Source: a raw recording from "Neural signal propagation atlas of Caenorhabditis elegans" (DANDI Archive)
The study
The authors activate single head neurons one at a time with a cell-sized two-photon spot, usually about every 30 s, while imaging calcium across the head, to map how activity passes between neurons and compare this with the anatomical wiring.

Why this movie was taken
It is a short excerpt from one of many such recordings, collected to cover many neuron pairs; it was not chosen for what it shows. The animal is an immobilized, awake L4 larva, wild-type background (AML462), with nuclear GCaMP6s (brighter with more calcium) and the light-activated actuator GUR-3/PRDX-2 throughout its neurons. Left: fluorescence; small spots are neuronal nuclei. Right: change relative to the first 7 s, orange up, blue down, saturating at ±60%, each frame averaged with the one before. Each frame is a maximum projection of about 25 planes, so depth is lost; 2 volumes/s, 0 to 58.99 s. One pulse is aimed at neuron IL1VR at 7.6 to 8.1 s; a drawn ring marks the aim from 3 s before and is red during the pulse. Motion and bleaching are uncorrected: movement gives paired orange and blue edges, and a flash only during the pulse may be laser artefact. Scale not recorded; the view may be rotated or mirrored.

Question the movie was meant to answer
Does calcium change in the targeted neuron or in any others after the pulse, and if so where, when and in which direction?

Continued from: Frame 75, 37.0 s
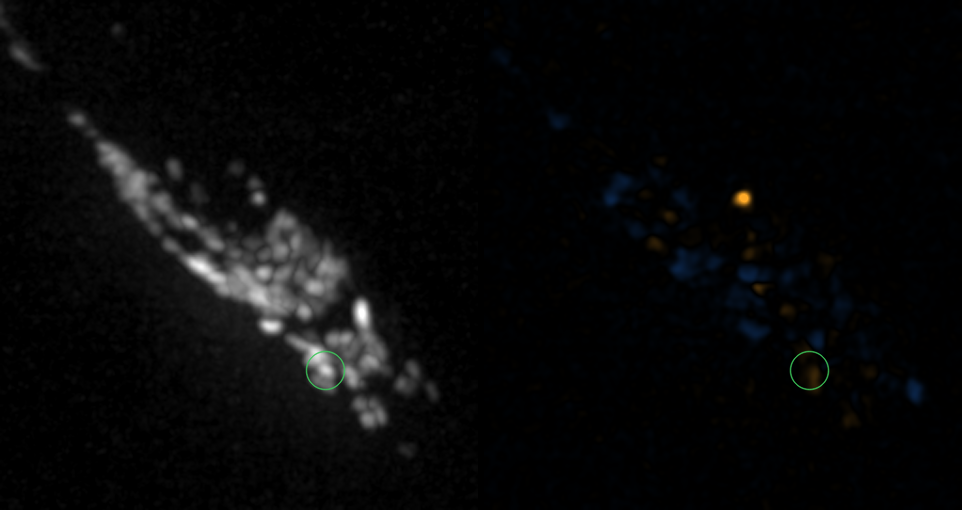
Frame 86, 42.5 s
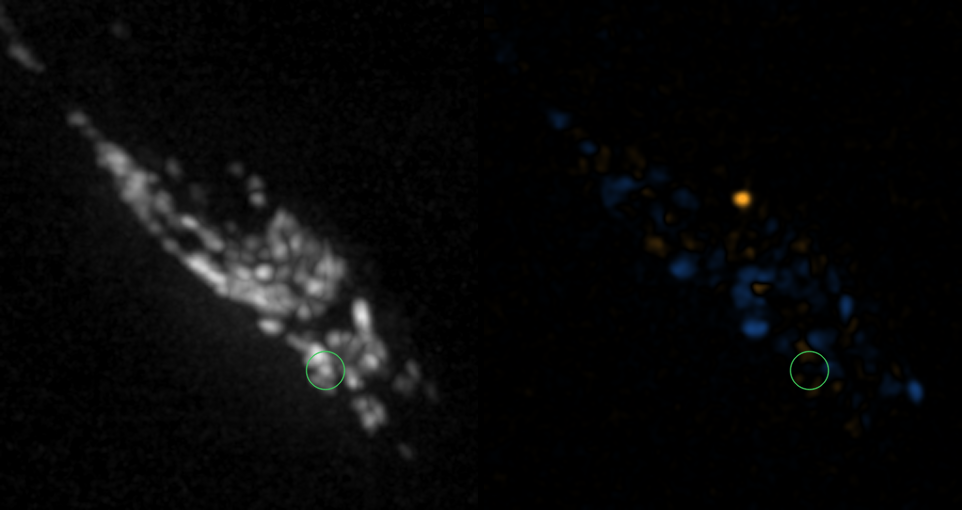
IL1VR has returned essentially to its pre-pulse calcium level, about 34 s after stimulation. Its weak rise is spread more broadly through the nucleus again at 38 to 39 s, shrinks to one margin by 40.5 s and is almost gone by 42.5 s. The off-centre strip at 37.0 s was therefore probably partly tissue shift, and clearance was still finishing. Pumps and buffers have probably removed nearly all the load, although bleaching could hide a small remainder.

The second neuron, on the far side of the larger cluster, stays near the map's ceiling. It now outlasts IL1VR's whole response, so its calcium entry is probably sustained by its own active state or by other inputs; whether IL1VR started it remains open.

The bright nucleus between IL1VR and the larger cluster and the elongated one near the presumed ring both look dimmer at 42.5 s. Both also dipped around 39 s and partly recovered, which favours shared displacement, on top of bleaching, over inhibition.

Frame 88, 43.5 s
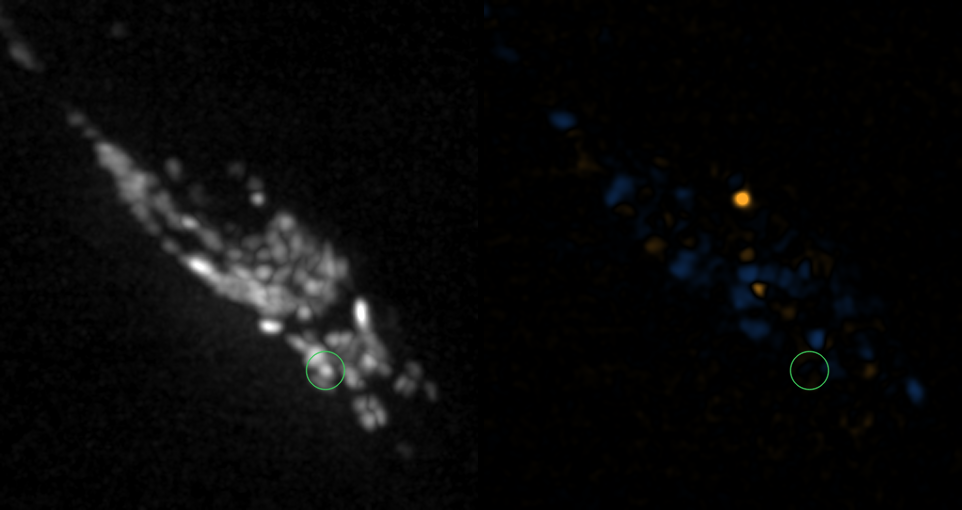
IL1VR stays at its pre-pulse calcium level about 35 s after stimulation, with no second rise, while the second neuron on the far side of the larger cluster keeps a compact, near-ceiling signal. That neuron's calcium entry probably still continues through its own active state or other inputs, and nothing here shows whether IL1VR started it.

The tissue itself shifted between 43.0 and 43.5 s. The nucleus between IL1VR and the larger cluster, the elongated one near the presumed ring and the bright one along the larger cluster's edge all sharpen and brighten together within one volume, while a bright central nucleus fades. Such abrupt, opposite changes in separate cells fit altered depth or less motion blur better than slow nuclear calcium. The first two had looked dim at 42.5 s, so their quick recovery further weakens inhibition as the cause. A small rise within the larger cluster strengthens, but its dim surround makes displacement likely.

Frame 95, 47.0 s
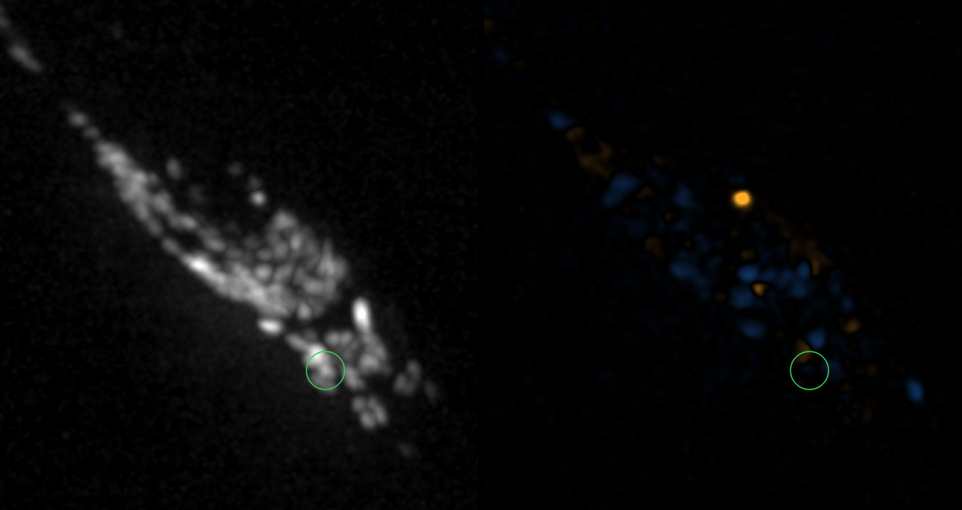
The second neuron, on the far side of the larger cluster, takes another step up. Its signal shrinks slightly at 44.0 to 45.0 s, then climbs to about three times its resting brightness by 46 to 47 s. The map is already near its ceiling and barely shows this, but the fluorescence does, and the dim nucleus beside it does not brighten. Tissue movement is therefore an unlikely cause, and calcium entry has probably increased again, long after IL1VR's response ended. That favours the cell's own active state or other inputs over continuing drive from IL1VR.

IL1VR stays near its pre-pulse calcium level about 39 s after stimulation. A weak rise persists at the margin nearest the presumed ring, in the adjoining nucleus that rose earlier, while IL1VR's own nucleus does not fill. The two cells' signals have separated, again arguing that the neighbour's rise was not blur.

Among the bright nuclei that sharpened at 43.5 s, some have softened again while the elongated one has not, which fits movement as the cause. Several nuclei near the middle of the larger cluster stay low, as does one at the smaller cluster's far end. The far-end loss is too large for bleaching; a slow calcium decline or a lasting change of depth is likelier.

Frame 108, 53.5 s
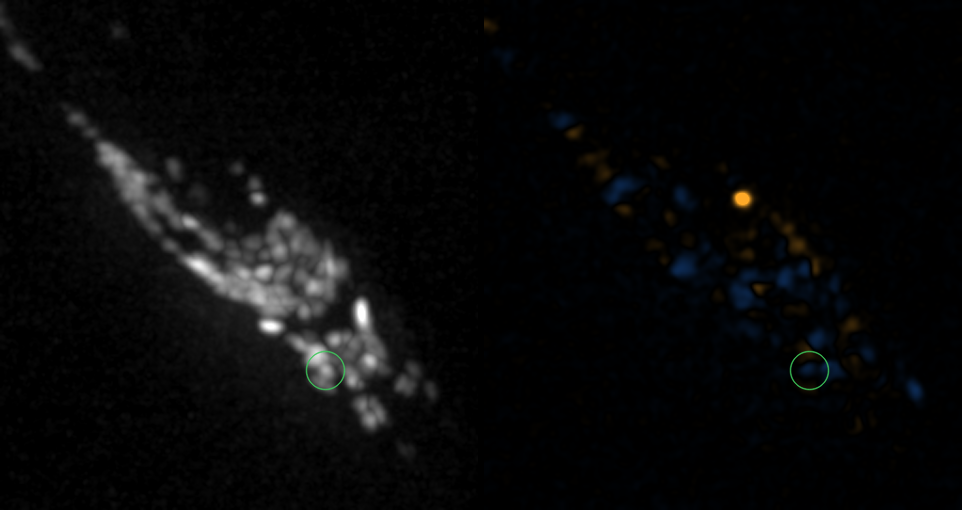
IL1VR remains quiet about 45 s after the pulse. Its nucleus shows no renewed rise and has drifted 15 to 20% below its pre-pulse level by 53.5 s. Most nuclei lose only a few percent over the same time, so bleaching is too small to explain it. A calcium undershoot after the long response, or a change in the nucleus's depth, is likelier, and active suppression cannot be excluded.

The second neuron, on the far side of the larger cluster, stays at or near the map's ceiling throughout, and its fluorescence holds at nearly three times rest without visible decay. It has now been elevated for more than 30 s. Plateau potentials are known in some *C. elegans* neurons, including ASE and RMD (PMC7704255), and this cell may be doing something similar, or receiving steady input. The start from IL1VR remains unproven.

A band of weak rises along the larger cluster's far edge strengthens by 52.5 s, then breaks into fragments at 53.5 s. At that same moment, the nucleus between IL1VR and the larger cluster sharpens again and loses most of its dimming, again favouring movement over inhibition.

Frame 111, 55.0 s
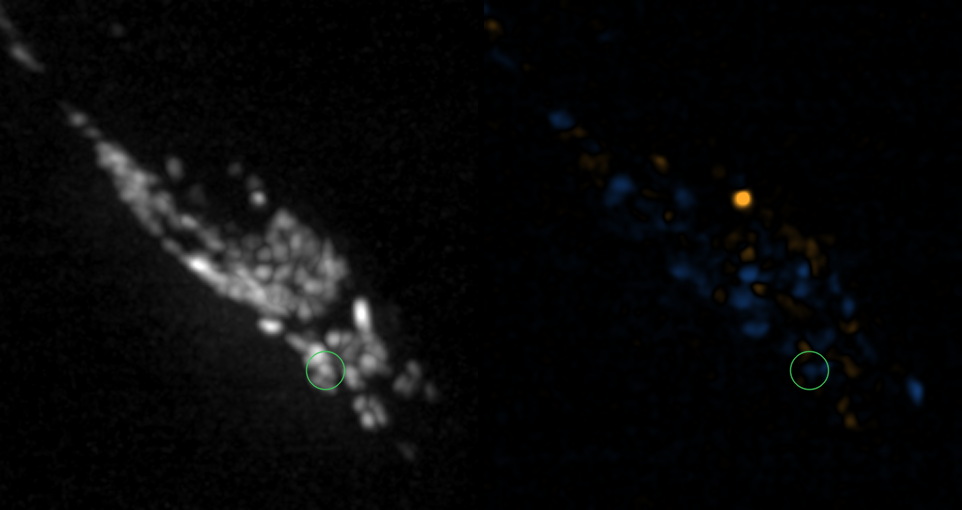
IL1VR stays quiet about 47 s after the pulse, while the second neuron, on the far side of the larger cluster, keeps its calcium high without interruption. IL1VR's nucleus remains about 20% below its pre-pulse level in every volume, so the dip at 53.5 s was not single-volume flicker. It sits beside a weakly raised neighbour and next to an equally dim patch outside the target, so a lasting displacement, especially in depth, may contribute. Bleaching of a few percent is too small to account for it, which leaves a calcium undershoot as the main biological reading.

The second neuron's spot stays compact while the pattern around it rearranges, so its signal does not depend on that movement. It remains close to three times its resting brightness, and continued calcium entry remains the likeliest explanation.

Elsewhere the tissue shifts again around 54.5 s. The nucleus between IL1VR and the larger cluster loses the brightness it had regained, while the dip along the larger cluster's edge weakens and the raised band on the far edge regroups. These opposite, near-simultaneous changes reveal no new neuronal response.

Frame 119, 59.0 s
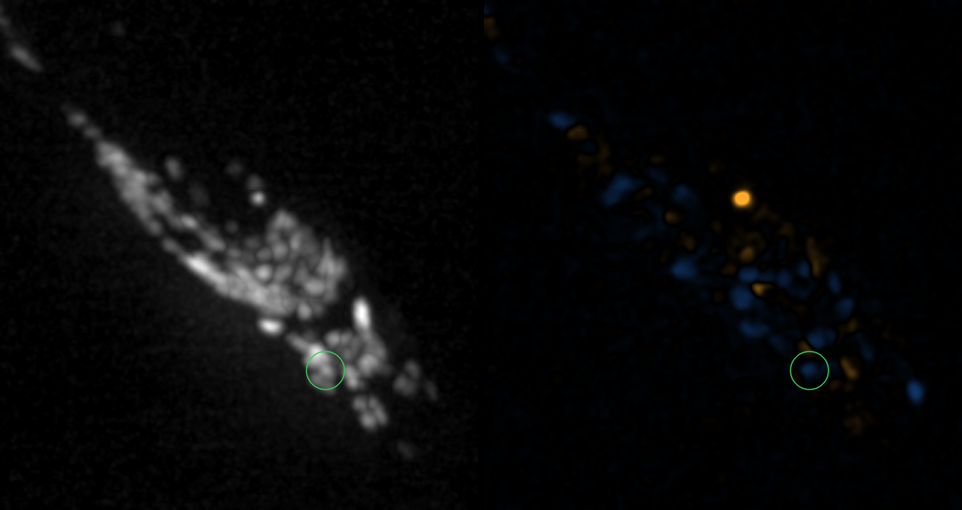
IL1VR remains quiet to the end of the recording, about 51 s after its pulse, and ends about 20 to 25% below its pre-pulse level. The dip sits centrally in the nucleus, while the dim patch just outside has faded. That weakens displacement within the plane. Most nuclei bleach by only a few percent, so a calcium undershoot after the long response, or a slow depth change, fits better.

The second neuron, on the far side of the larger cluster, keeps a compact signal. Having been strongly raised for almost 40 s, it is still nearly three times its resting brightness with no decay, so it is probably still admitting calcium. A streak beside IL1VR in the smaller cluster strengthens from 56.5 s, but its narrow shape and the shifting surroundings make a displaced edge likelier than a late partner response.

Overall, IL1VR shows a delayed, reversible calcium rise; a nucleus and a dim structure adjoining it rise with it, perhaps from the same light; and one distant neuron rises later and stays high. A causal link from IL1VR to any of them would need repeated trials. A far-end nucleus of the smaller cluster has lost about half its signal, but gradually and not in step with the pulse, so no inhibition by IL1VR can be claimed.

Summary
The worm's head neurons surround the nerve ring, where they signal through synapses, gap junctions and neuropeptides. Light acting on GUR-3/PRDX-2 should depolarize IL1VR, and nuclear GCaMP6s reports the resulting calcium with some lag. Before the pulse (7.6–8.1 s), the network showed only weak, mixed fluctuations. IL1VR's brightening at 8.0 s was mostly laser light, since its nucleus was at baseline at 8.5 s. A rise of about 10% was present from 9.0 s, steepened from about 12.5 s, and reached the map's ceiling by about 17 s. Slow clearance began soon after 20 s, quickened from 25 s, and was essentially complete by 42.5 s, probably by pumps and buffers as influx waned.

Two structures touching IL1VR also rose: a dim one toward the interior of the smaller cluster, raised from about 9 s and faded by about 25 s, and a bright nucleus toward the presumed ring, up by about a quarter at 16–26 s. A second, distant neuron, on the far side of the larger cluster, crept up from about 14 s, doubled by 20.5 s, and stepped up again at 46–47 s to about three times rest, where it stayed. Most other changes fit tissue displacement.

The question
The movie answers this partly. Calcium rises in the targeted neuron: the frames at 14.5 and 24.5 s show IL1VR clearly raised after the light has gone, and 43.5 s shows its recovery. The rise starts within about a second of the pulse and builds slowly, as in other targeted neurons of this dataset, so a direct effect is likely, but one trial cannot prove it.

Other cells also rise. The two adjoining structures may be driven by stray light, coupling or synapses. The distant neuron is strong at 24.5 s and persists at 43.5 and 59.0 s; whether IL1VR caused this is unresolved, because spontaneous activity would look the same. Some nuclei decrease by far more than the few percent of bleaching, most clearly one at the smaller cluster's far end, but gradually and out of step with the pulse, and depth is lost, so inhibition by IL1VR is not shown.

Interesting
First, IL1VR's calcium builds mainly 4–9 s after a half-second pulse and takes more than 20 s to clear. Other targeted neurons (RMDVR, SMDDL, AIYR, SAADL) show similar slow ramps, so GUR-3/PRDX-2 signalling that outlasts the light is likelier than returning network input. I am fairly sure of the time course, moderately of the cause. Repeating the pulse in *unc-13* and *unc-31* mutants, and in animals lacking GUR-3/PRDX-2, would test this.

Second, the distant neuron stays high and even climbs after IL1VR has recovered. It may hold a plateau state, receive other input, or be spontaneously active. The lasting rise is clear; its link to IL1VR is uncertain. Identifying the cell, repeating pulses with sham controls, and silencing it mid-plateau would test this.

Third, IL1VR's two neighbours rise with it, and the inner one starts as early as IL1VR does. The rises are probably real, but spill of the laser spot is as likely as a synaptic or electrical response. Stepping the spot away from IL1VR, and repeating the aimed pulse without transmission, would separate these.

Fourth, IL1VR ends 20–25% below baseline, and the nucleus at the smaller cluster's far end loses about half its signal while its neighbours do not change. Bleaching is too small for either; calcium undershoot, slow decline or a depth shift could explain them, with low confidence in which. A calcium-insensitive red nuclear reference with three-dimensional tracking would decide.

